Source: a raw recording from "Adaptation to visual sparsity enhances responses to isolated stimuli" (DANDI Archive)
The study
The authors image genetically targeted neurons of the motion-vision pathways in the optic lobe of living, head-fixed fruit flies by two-photon microscopy while the fly views light and dark patterns. They ask whether and how responses depend on stimulus sparsity, that is, whether contrast changes are rare and isolated or dense. The optic lobe is built of repeating columns; neighbouring columns serve neighbouring points of the visual field.

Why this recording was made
It is one of many, covering several cell types and flies. Here L1 lamina neurons, an input to the ON (brightening) pathway, express GCaMP6f (brighter = more calcium) in a female aged 2-7 days (listed genotype +;UASGC6f_L1(5a);+). One optic-lobe plane; layers are not labelled. Top: fluorescence. Bottom: difference from each pixel's median in this clip (grey none, white brighter, black dimmer). The clip is the first minute of 15 min: 195 frames, each averaging 4 raw frames at a stated 13 frames/s (the file also carries a conflicting rate of 3), so faster events are blurred. Background was subtracted and the images smoothed; bleaching and motion were not further corrected. Paired black and white edges may be motion; faint stripes, stray stimulus light. Stimulus identity, stimulus times and scale are not recorded. The clip was not chosen for its content and may be uneventful.

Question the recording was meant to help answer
How does calcium in L1 neurons change during visual stimulation, and does this depend on the sparsity of the stimulus?

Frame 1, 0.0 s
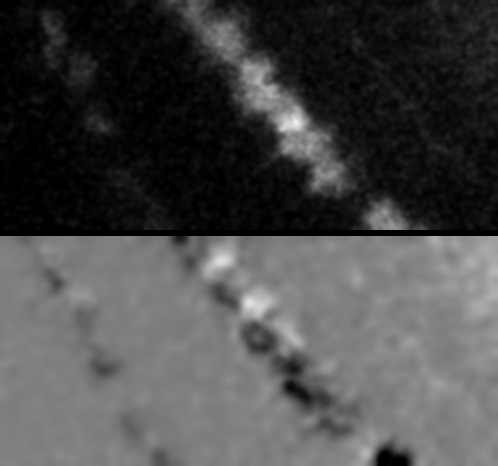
L1 neurons carry photoreceptor signals from the lamina into the medulla, one L1 per column. From other work, light makes photoreceptors release histamine, which opens chloride channels on L1. L1 therefore hyperpolarizes and its terminal calcium falls in light, then rises in darkness. These are graded changes rather than spikes. L1 releases glutamate, which inhibits targets such as Mi1, so the sign flips again and brightening excites the ON pathway. The experiment asks whether L1's calcium swings differ when contrast changes are rare or dense.

Here GCaMP6f marks a strong beaded row of L1 arbors and a much fainter parallel row. These are probably the two medulla levels where L1 arborizes, M1 and M5, though which is which cannot be told. Each swelling likely represents about one column, so neighbours along the row sample neighbouring points in space.

The arbors already hold measurable resting signal, and it is uneven: two swellings toward one end exceed their median, while several toward the other end, and patches of the faint row, lie below it. This could reflect columns seeing different luminance. However, brighter and darker flanks sit side by side, so displaced tissue explains at least part of it. One frame cannot show a response.

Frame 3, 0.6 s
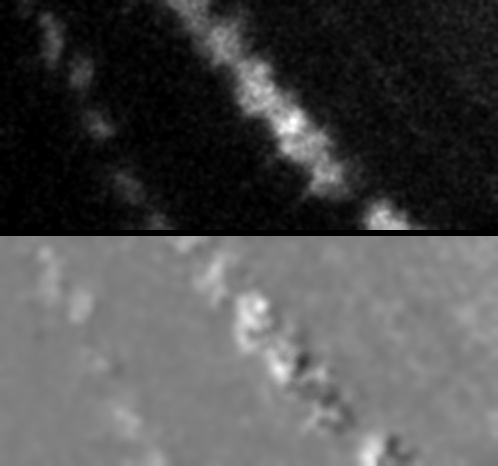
L1 terminal calcium probably rises in the faint row over this half second, while the tissue also settles sideways. All five of its swellings go from 20–45% below their medians to 10–50% above, in step and without dark partners. The strong row changes far less, from about 9% below to 5% above, and its bright flank moves from the side facing away from the faint row to the side facing it. That flank marks a shift of only about one twenty-fifth of the spacing between columns, too little to produce the faint-row gain.

The grain in unlabelled tissue, which stray screen light raises, is low here, so the screen is probably dark. Darkness would relieve L1 of histamine, depolarize it and raise terminal calcium. However, the first frame was blurred, and another fly whose recording starts in the same way shows no such rise. Focus settling as scanning began may therefore contribute.

The earlier column-to-column differences now look less like local luminance, since they reorganized along with the movement.

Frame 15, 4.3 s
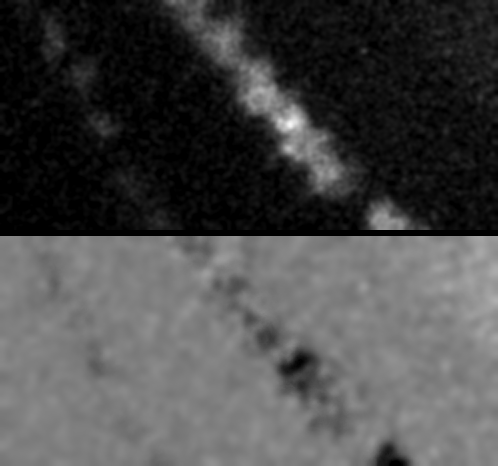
L1 terminal calcium falls in both rows at 4.3 s, most likely because the screen has just brightened. The grain in unlabelled tissue, which stray screen light raises, is low until 3.7 s, climbs at 4.0 s and is about half as high again by 4.3 s. In step, the faint row drops from about 5% above its median to 18% below within one frame, and the strong row to 10% below, with one mid-row column dimming most. Light would make photoreceptors release histamine, hyperpolarizing L1, closing its calcium channels and cutting glutamate release, so that ON targets are freed from inhibition.

Before this, while the screen was probably dark, the faint row eased slowly from about 35% to 13% above its median. That fits the transient part of L1's response waning in steady darkness, as in other work (PMC8967382). The swelling at the row's end had been darkening since about 1.8 s, and small reshuffling patches in the strong row are probably movement.

Diffuse signal beyond the strong row rises at the same moment; its source is unclear.

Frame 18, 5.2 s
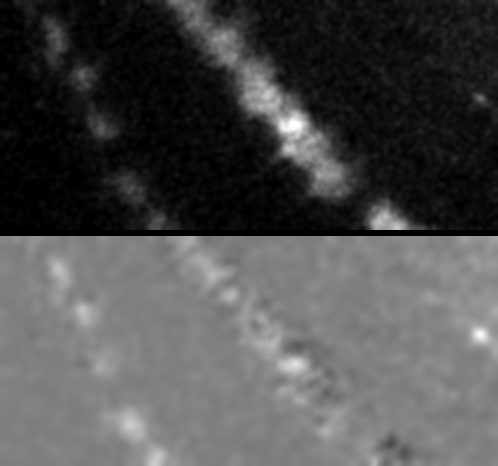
L1 terminal calcium stays low while the screen is bright and rebounds when it darkens at 5.2 s. Stray-light grain in unlabelled tissue remains high through 4.9 s, and the faint row stays at or below its median. The strong row recovers to within a few percent by 4.6 s, so its fall at light onset is brief, as expected of a cell that mainly signals change. Only the swelling at its end stays clearly low.

At 5.2 s the grain drops and the faint row jumps to about 56% above its median in one frame, across all its swellings and without dark partners. The strong row rises by only about 7%. Less histamine would depolarize L1, raise terminal calcium and increase glutamate release onto ON targets. The unequal percentages largely reflect resting brightness, since the strong arbors start several times brighter, so both rows can belong to the same L1 neurons.

A small spot beyond the strong row flashes at the same moment. It is probably another labelled process that responds briefly to darkening.

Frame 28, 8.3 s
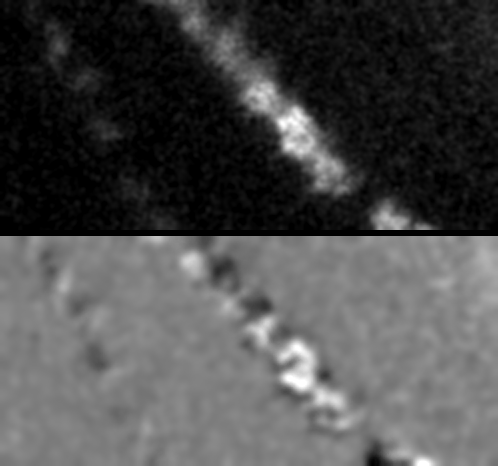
L1 terminal calcium follows the screen as it goes bright, dark and bright again. The faint row's rise is already fading at 5.8 s and reaches its median by 6.2 s, when stray-light grain shows that light has returned. It rises to about 40% above its median at 7.4 s as the grain falls, and lies slightly below by 8.3 s after the grain climbs once more. The strong row also peaks at 7.4 s, about 15% above its median. Darkness thus depolarizes L1 and raises glutamate release onto ON targets, and light reverses both.

A mid-row group behaves more slowly. It begins to brighten at 5.8 s, dims at the 6.2 s light onset, and is high again by 6.5–6.8 s, before the next darkening. It peaks near 7.4–7.7 s and stays above its median at 8.3 s. These columns may recover quickly from each light onset, or see different local luminance.

Flanks along the strong row at 6.2 s mark a sideways shift of about one twenty-fifth of a column spacing. Movement of that kind shapes the edges but does not produce the faint-row swings.

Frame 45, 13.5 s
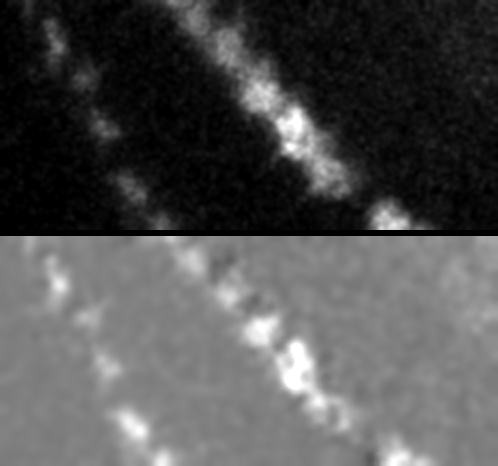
L1 arbors in both rows now rise and fall together, in time with a screen that probably alternates between about 1 s of light and 1 s of darkness. Stray-light grain falls at 9.2, 11.4 and 13.2 s. The faint row climbs each time, to about 40%, 61% and 83% above its median, and drops to about 10% below during the bright halves. The strong row rises to 13–19% at the same moments. Each darkening depolarizes L1, raises terminal calcium at both levels and should pulse glutamate release onto ON targets. Since every faint-row swelling takes part, the change is probably full-field.

This settles the 8.3 s objection that the faint row does not follow the strong one. The mid-row group stays above its median throughout, because it recovers within each bright half rather than staying suppressed. Its elevation is therefore not a separate sustained response to darkness.

Dark outer flanks toward one end of the strong row show a small lasting displacement. Repeated depth movement is now unlikely, since another fly shown what appears to be the same sequence pulses at the same times.

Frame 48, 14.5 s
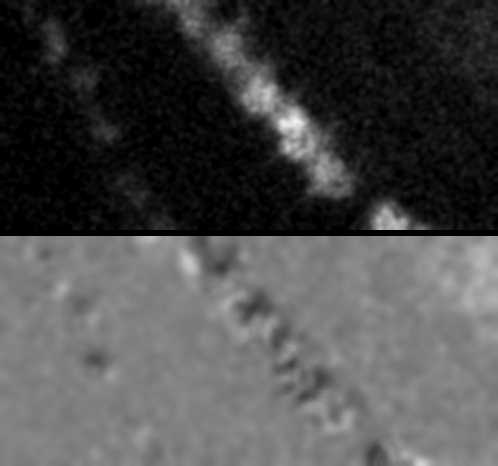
L1 calcium falls in both rows as the screen brightens again near 14.2 s. The faint row eases from about 83% to 70% above its median by 13.8 s, while the screen is still dark, so this first part is probably the response waning on its own. It is still about 43% above at 14.2 s, when stray-light grain begins to climb, and reaches its median by 14.5 s. The strong row holds near 18% through 13.8 s, then goes to 11% and about zero over the same two frames. Renewed histamine would hyperpolarize L1, close calcium channels and cut glutamate release, freeing ON targets from inhibition.

The mid-row group, high in earlier bright halves, drops to its median here, as it briefly does after other light onsets.

The paired flanks toward one end of the strong row persist as the mid-row brightness vanishes, so lasting sideways displacement alone did not create that brightness. Diffuse signal beyond the rows rises at 14.5 s, probably also in response to the light step.

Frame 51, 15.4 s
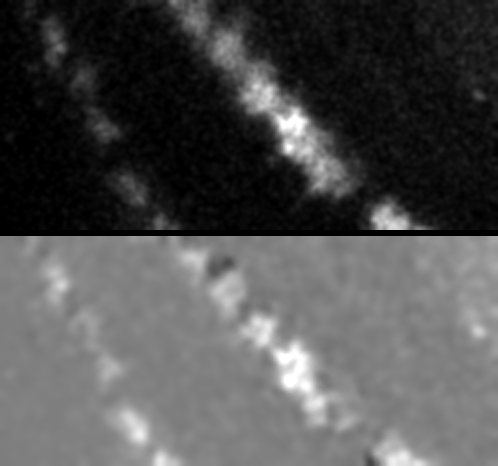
L1 terminal calcium rises again at 15.4 s, when the screen darkens. Stray-light grain stays high through 15.1 s and the faint row stays about 10% below its median. The grain then drops by a quarter or more within one frame. The faint row jumps to about 66% above its median, without dark partners, as the strong row reaches 16%. Relief from histamine would depolarize L1 and increase glutamate release onto ON targets.

Mid-row arbors recover earlier, while the screen is still bright, to about 12% above their medians by 15.1 s. They did the same in previous bright halves, so this is not an early response to the darkening. It fits a fall at light onset that is transient in these columns, whereas the faint row stays suppressed until darkness. Dark outer flanks show that small sideways movement adds to the pattern.

The small spot beyond the strong row returns with the darkening, as at 5.2 s. Its repeated appearance at dark onset suggests a labelled process that responds briefly, rather than one depth being revisited.

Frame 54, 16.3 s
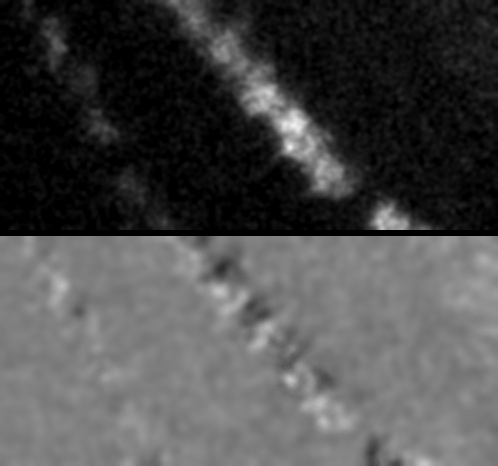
L1 terminal calcium stays high for about half a second of darkness, then falls in both rows when light returns at 16.3 s. The faint row peaks about 82% above its median at 15.7 s, eases to 71% at 16.0 s and is only 12% above one frame later, just as stray-light grain jumps. The strong row goes from about 15% to its median in the same frame, with the mid-row pair losing its 22% excess completely. Renewed histamine would hyperpolarize L1, stop calcium entry and cut glutamate release onto ON targets. So complete a loss within about 0.3 s lies at the fast end of GCaMP6f's decay (PMC5138832), so it needs calcium entry to stop abruptly.

The small spot beyond the strong row is gone by 15.7 s while both rows stay bright, so its response to darkening is much briefer than theirs.

The flanks at 16.3 s resemble those at 14.8 s, so small sideways displacement persists without the mid-row brightness and cannot alone explain it.

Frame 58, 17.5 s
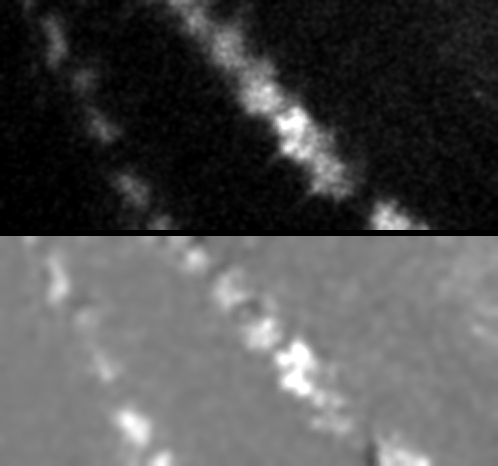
L1 terminal calcium rises again in both rows as the screen darkens near 17.2 s, the latest of a regular series. Stray-light grain is high through 16.9 s and has fallen by 17.2 s. The faint row moves from about 8% below its median to 17% above, then to 80% at 17.5 s, mostly without dark partners. Its strongest gain is in two swellings at one end. The mid-row pair of the strong row is already bright at 16.9 s, while the screen is still light. That repeats its recovery within each bright half rather than leading the response to darkness.

Faint-row rises now fall near 5.2, 7.4, 9.3, 11.4, 13.4, 15.4 and 17.4 s, about every 2 s, and each coincides with a fall in stray light. Repeated full-field darkening, depolarizing L1 and pulsing glutamate onto ON targets, explains this far better than body or brain movement. A second fly's L1 arbors pulse on the same schedule.

The small spot returns weakly at 17.2–17.5 s, again at dark onset.

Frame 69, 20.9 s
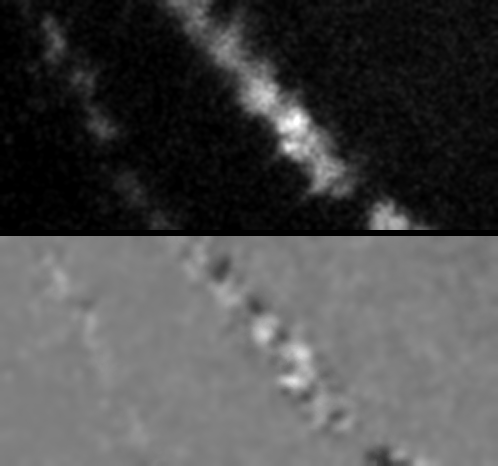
L1 terminal calcium declines gradually in both rows although the screen stays dark, so the response itself is adapting. Stray-light grain remains low throughout, and the darkness that began near 17.2 s outlasts the earlier dark halves of about 1 s. The faint row falls from about 80% above its median at 17.8 s to 12% at 20.9 s, with a time constant near 1.6 s. The strong row eases from 15% to 3%. This is slower than GCaMP6f decay alone and unlike the abrupt loss when light returned at 16.3 s. As L1's depolarization wanes, glutamate release onto ON targets should taper rather than stop. From other work, L1 responds to a luminance drop with a transient followed by a smaller sustained component (PMC8967382).

No new rise appears near 19.5 s because the light does not return, which supports the screen, rather than an internal rhythm, as the pacemaker of the earlier pulses. Paired flanks reappear and the swelling at the row's end darkens, so slight drift continues.

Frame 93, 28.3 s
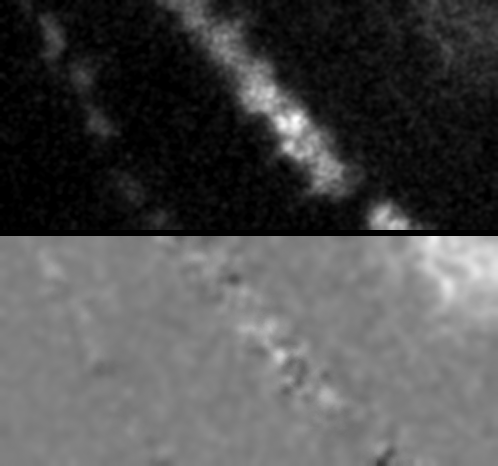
L1 terminal calcium first falls as the long darkness ends, then stays low apart from one brief, local-looking rise near 27.1 s. By 21.5 s stray-light grain has risen to a level between the earlier bright and dark halves. The faint row drops to about 20% below its median and the strong row to 5% below. Light would hyperpolarize L1 and reduce glutamate release. The faint row then sits 10–20% low while the screen appears steady.

At 26.8 s the faint-row swelling at one end brightens first. By 27.1 s all five are 18–72% up, and by 27.4 s the rise is gone. The strong row follows rather than leads: its arbors at the same end peak at 27.1 s and its mid-row at 27.4 s. A small dark object or edge sweeping across the columns would depolarize them in turn. Another fly shows a similar end-to-end progression at nearly the same time.

A fibrous patch appears beyond the strong row from 27.7 s, and in that fly too. It is thus probably linked to the stimulus, perhaps L1 axons or other labelled processes.

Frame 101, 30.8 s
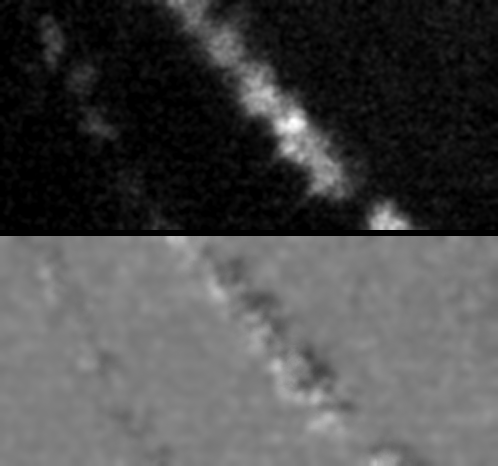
L1 terminal calcium probably stays near its resting level here, with no shared rise like that at 27.1 s. A few mid-row arbors are slightly above their medians from 28.6 to 29.8 s, but the bright spots reshuffle between frames. The faint row slips from about its median to 10% below. Stray-light grain is steady, so the screen's overall brightness is probably steady too, and graded L1 release onto ON targets may be as well.

The fibrous patch beyond the strong row blurs at 28.6 s and is gone by 29.2 s, while both rows keep their shape and brightness. The patch fades at the same time in another fly on the same schedule. It is therefore more likely a labelled structure, such as L1 axons, reacting to the stimulus than mobile tissue or trachea.

By 30.8 s the strong row has bright flanks facing the faint row and dark flanks opposite along most of its length, so the L1 layer has probably shifted sideways, by a few percent of a column spacing, rather than changed calcium.

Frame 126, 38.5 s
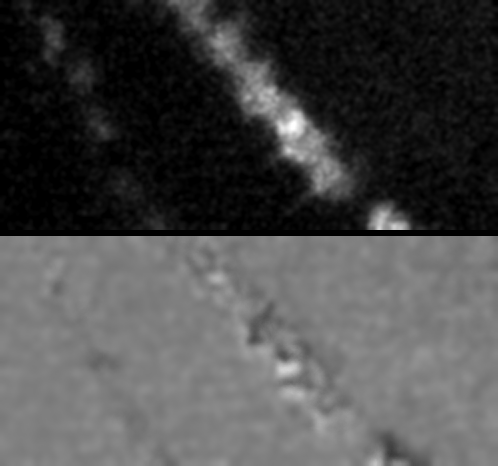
L1 terminal calcium probably stays near or slightly below its usual level here, with no shared rise in the frames seen. The best candidate for a calcium fall is at 36.0 s, when most strong-row arbors are mildly dim with few bright partners. The faint row is also below its median, most clearly at 34.5 s, and both rows largely recover by 37.2 s. Local brightening could do this by hyperpolarizing L1 and reducing glutamate release onto ON targets, but the dip is small, and a depth shift or gradual bleaching could contribute.

Movement explains the larger contrasts better. The bright flank facing the faint row at 30.8 s has moved to the opposite side by 34.5 s, so the L1 layer probably shifted back across its resting position. The patchy mid-row brightening at 32.0 s nearly recurs at 38.5 s, each time beside dark patches and without a faint-row rise, which suggests tissue revisiting a position more than selected columns depolarizing. Frames over a second apart could miss brief responses.

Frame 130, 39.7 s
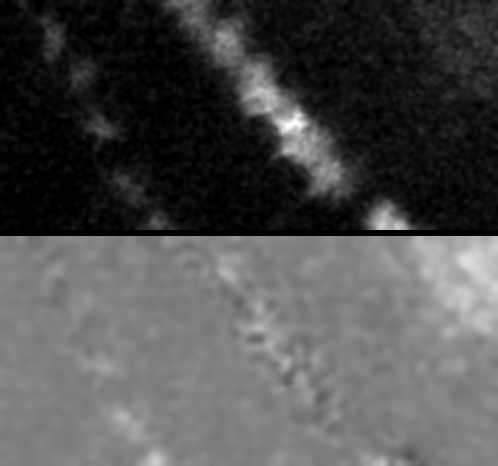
L1 terminal calcium begins to rise in part of the faint row at 39.7 s, probably as a dark stimulus reaches those columns. The row stays at or slightly below its median through 39.4 s. Then the two swellings at one end jump to about 60% above their medians and their neighbour to 20%, without dark partners, while the far end barely changes. Local darkening would depolarize these L1 neurons and raise their glutamate release onto ON targets. In two other flies on the same schedule the same end also brightens first within about half a second of this time, so a chance tilt of the tissue is unlikely. The strong row stays near its median, so its columns may lie elsewhere in the visual field or respond too weakly to see.

The patch beyond the strong row returns first, weakly at 39.1 s and clearly by 39.4 s. It does so at the same moment in both other flies. It is probably a labelled structure, perhaps L1 axons, reacting to the same stimulus from other points in the visual field.

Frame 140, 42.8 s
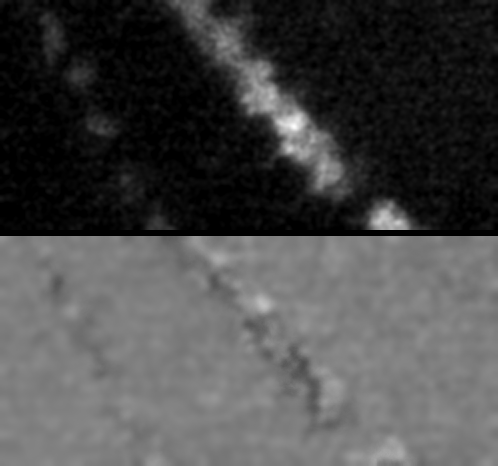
The rise in L1 calcium sweeps along the faint row, which suggests that a moving dark stimulus crosses neighbouring columns in turn. At 40.0 s all five swellings are bright, and the end that barely responded at 39.7 s has joined at about 43% above its median. By 40.3 s the first three are back near their medians while that far end is still 27% up, and by 40.6 s the row is at rest. A passing dark edge or bar would depolarize each L1 briefly and pulse glutamate onto its ON targets. The order also runs this way in two other flies on the same schedule, which a changing tilt would not predict.

Mid-row arbors of the strong row dip about 14% at 40.0 s and largely recover within one or two frames. Local brightening beside the dark stimulus could hyperpolarize those columns, but the cause is unclear. The patch beyond the strong row fades by 40.6 s and is gone by 41.2 s.

By 42.8 s dark flanks face the faint row with some bright patches opposite, so slight sideways displacement dominates.

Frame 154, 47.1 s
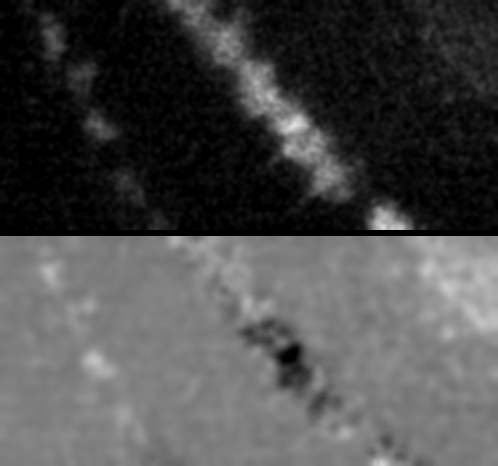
L1 calcium rises in sequence along the faint row, again as if a dark stimulus moved across the visual field. Both rows are steady until 46.2 s. The swelling at one end then leads, 72% above its median at 46.5 s. Its neighbour reaches about 130% at 46.8 s, and the next three are 22–42% up at 47.1 s, when the first has fallen below its median. The step of about 0.2–0.3 s per column is slower than the sweep near 39.7–40.3 s and runs the same way. Each column's L1 would depolarize as local luminance falls and pulse glutamate onto its ON targets, then shut off as light returns. Simple tilt would not give so ordered a wave.

At 47.1 s mid-row arbors of the strong row darken by about 15% without matching bright flanks. Different columns can do opposite things, so those may see brightening, which would hyperpolarize L1. The same dip accompanied the previous sweep.

The patch beyond the strong row returns, faintly at 46.5 s and strongly at 47.1 s. It again comes with a sweep, so it probably reacts to the same stimulus.

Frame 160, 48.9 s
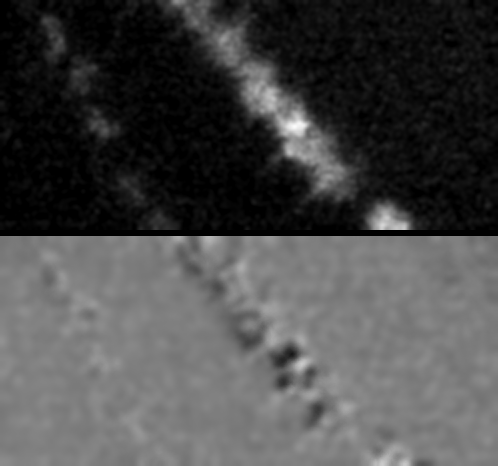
The wave of L1 calcium reaches the far end of the faint row and passes. At 47.4 s the last two swellings are brightest, about 46% and 27% above their medians. The first is still 25% below, and the two between are back at rest. By 47.7 s the whole row is within 10% of its median. Each L1 thus depolarizes for about half a second as the stimulus crosses its column, and its glutamate pulse onto ON targets should be equally brief. Two other flies on the same schedule show a wave in the same direction at 47.3–47.9 s, so this is most likely a moving dark stimulus rather than tilt.

The deep mid-row dip in the strong row eases to about 6–9% by 47.4 s and 3% by 47.7 s, so it too was brief.

A weak rise of 10–18% in the faint row follows at 48.0–48.9 s, and the patch beyond the strong row is fading by 47.7 s and gone by about 48.3 s. By 48.9 s dark flanks face the faint row with bright ones opposite, a small sideways displacement.

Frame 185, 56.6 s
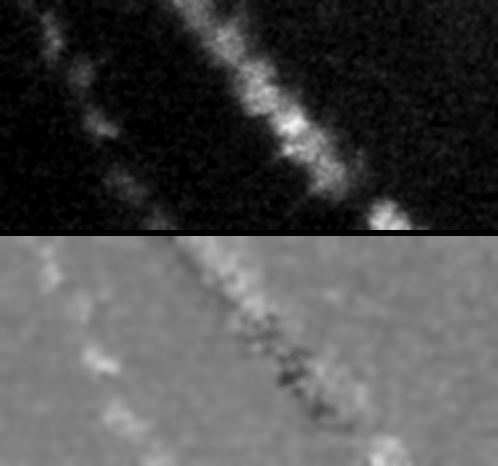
L1 calcium rises in sequence along the faint row again, now in the opposite direction to the sweep near 47 s. The row stays near its median through 56.0 s. At 56.3 s the swellings that came last before now lead, about 50% above their medians. By 56.6 s their neighbours are 50–70% up while the leading one is already falling. A dark stimulus moving the other way would depolarize these L1 columns in reverse order and pulse their glutamate release onto ON targets. Another fly on the same schedule shows the same reversed order at 56.0–56.6 s, which argues strongly against a tilt or depth shift.

Strong-row arbors at the leading end also brighten, by up to about 8%. The mid-row arbors remain a few percent below their medians, as they have on and off since 40.3 s. Uniform bleaching alone would not spare the row's end swelling, which has brightened slowly instead. Gradual sideways drift, seen as bright outer flanks, probably contributes to both trends, though locally lower L1 calcium remains possible.

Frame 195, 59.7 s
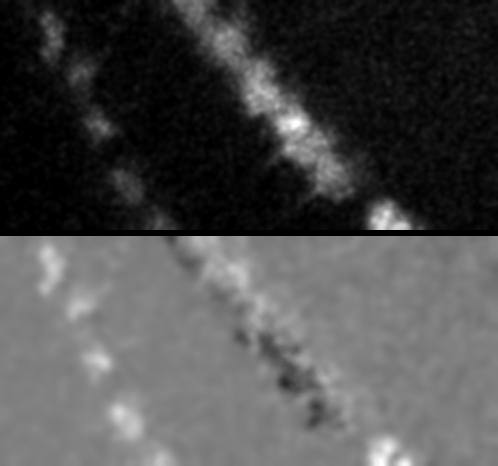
L1 calcium completes the sweep, falls to rest, and then rises across the whole faint row because the screen goes dark. The wave reaches the far swellings at 56.9 s, about 130% and 90% above their medians, while the first is already at rest. By 57.5 s the row is near its median and mid-row arbors of the strong row dip about 11%, as after earlier sweeps.

Stray-light grain falls from 57.8 s to its dark level at 58.2 s. The faint row jumps to about 79% above its median in every swelling, without dark partners, and is still about 64% up at 59.7 s. The strong row rises only from 5% below to 3% above. Less histamine would depolarize L1 across the field and restore glutamate release onto ON targets. Two other flies on the same schedule darken and respond at the same time. The small spot beyond the strong row also flashes at 58.2 s, as at earlier dark onsets.

Bright outer and dark inner flanks mark a sideways displacement of about one twenty-fifth of a column spacing. That cannot produce the faint-row rise. The weak strong-row response may reflect slow drift or bleaching.

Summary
L1 neurons relay photoreceptor signals into the medulla. From other work, light hyperpolarizes L1 through histamine, lowering terminal calcium and glutamate release. Darkening does the reverse, so glutamatergic inhibition of ON targets such as Mi1 makes brightening excite the ON pathway (PMC6845231).

Here two rows of L1 arbors, probably M1 and M5, follow the screen with that sign. Stimulus times are not recorded, but the grain in unlabelled tissue rises and falls with stray screen light and reveals the main steps. From 4.0 to 17 s the screen probably alternates about 1 s bright and 1 s dark. Both rows brighten at each darkening (5.2, 7.4, 9.2, 11.4, 13.2, 15.4 and 17.2 s). The faint row peaks 40–83% above its median, the strong row 7–19%, and both dim in the light. In the longer darkness to 20.9 s the response decays over about 1.6 s.

Light then returns at an intermediate level by 21.5 s, and L1 calcium is low. Brief rises sweep along the faint row near 27, 40, 47 and 56.5 s, the first and last in one direction and the middle two in the other. At 58.2 s the screen darkens and the whole faint row brightens. Sideways movement is real but reaches only about one twenty-fifth of a column spacing.

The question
The movie answers the first half well: L1 calcium rises when the screen darkens and falls when it brightens. The response to darkness is partly transient, and a rise can end within about 0.3 s of light returning. Other flies on the same schedule respond at the same times, so tissue movement is not the main cause.

The sparsity half stays open. Frequent flashes before 17 s are followed by rare events that look like dark stimuli moving across columns. Single swellings reach similar peaks in both: the most responsive one rises about 70–180% during flashes and about 70–130% during sweeps. But the stimuli probably also differ in area, contrast, duration and background, and their identity is inferred, so this is no test of sparsity. Responses to known sparse and dense stimuli, matched in contrast and mean luminance, are needed.

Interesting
1. L1 activity travels from column to column, taking about 0.9 s across five swellings at 46.5–47.4 s and returning in the opposite direction at 56.3–56.9 s. A dark edge or bar crossing the visual field is very likely, since other flies show the same orders. Mapping each column's receptive field with single moving bars would test it.

2. The two arbor levels differ in time course. The faint row stays suppressed through each bright half, whereas a mid-row group of the strong row recovers within about 0.6 s. The strong mid-row also dips 11–15% around three sweeps (40.0, 47.1 and 57.5 s). This could mean layer-specific calcium handling or different columns; confidence is low. Imaging both arbors of single L1 cells with a calcium-insensitive red marker would test it.

3. A fibrous patch beyond the strong row lights up near 28, 40 and 47 s, and more weakly near 57 s. It does so at nearly the same times in other flies. L1 axons or other labelled processes driven by the stimulus are likelier than mobile trachea, but the cell type is unknown. Volumetric imaging toward the lamina, with flies lacking GCaMP as control, would test this.

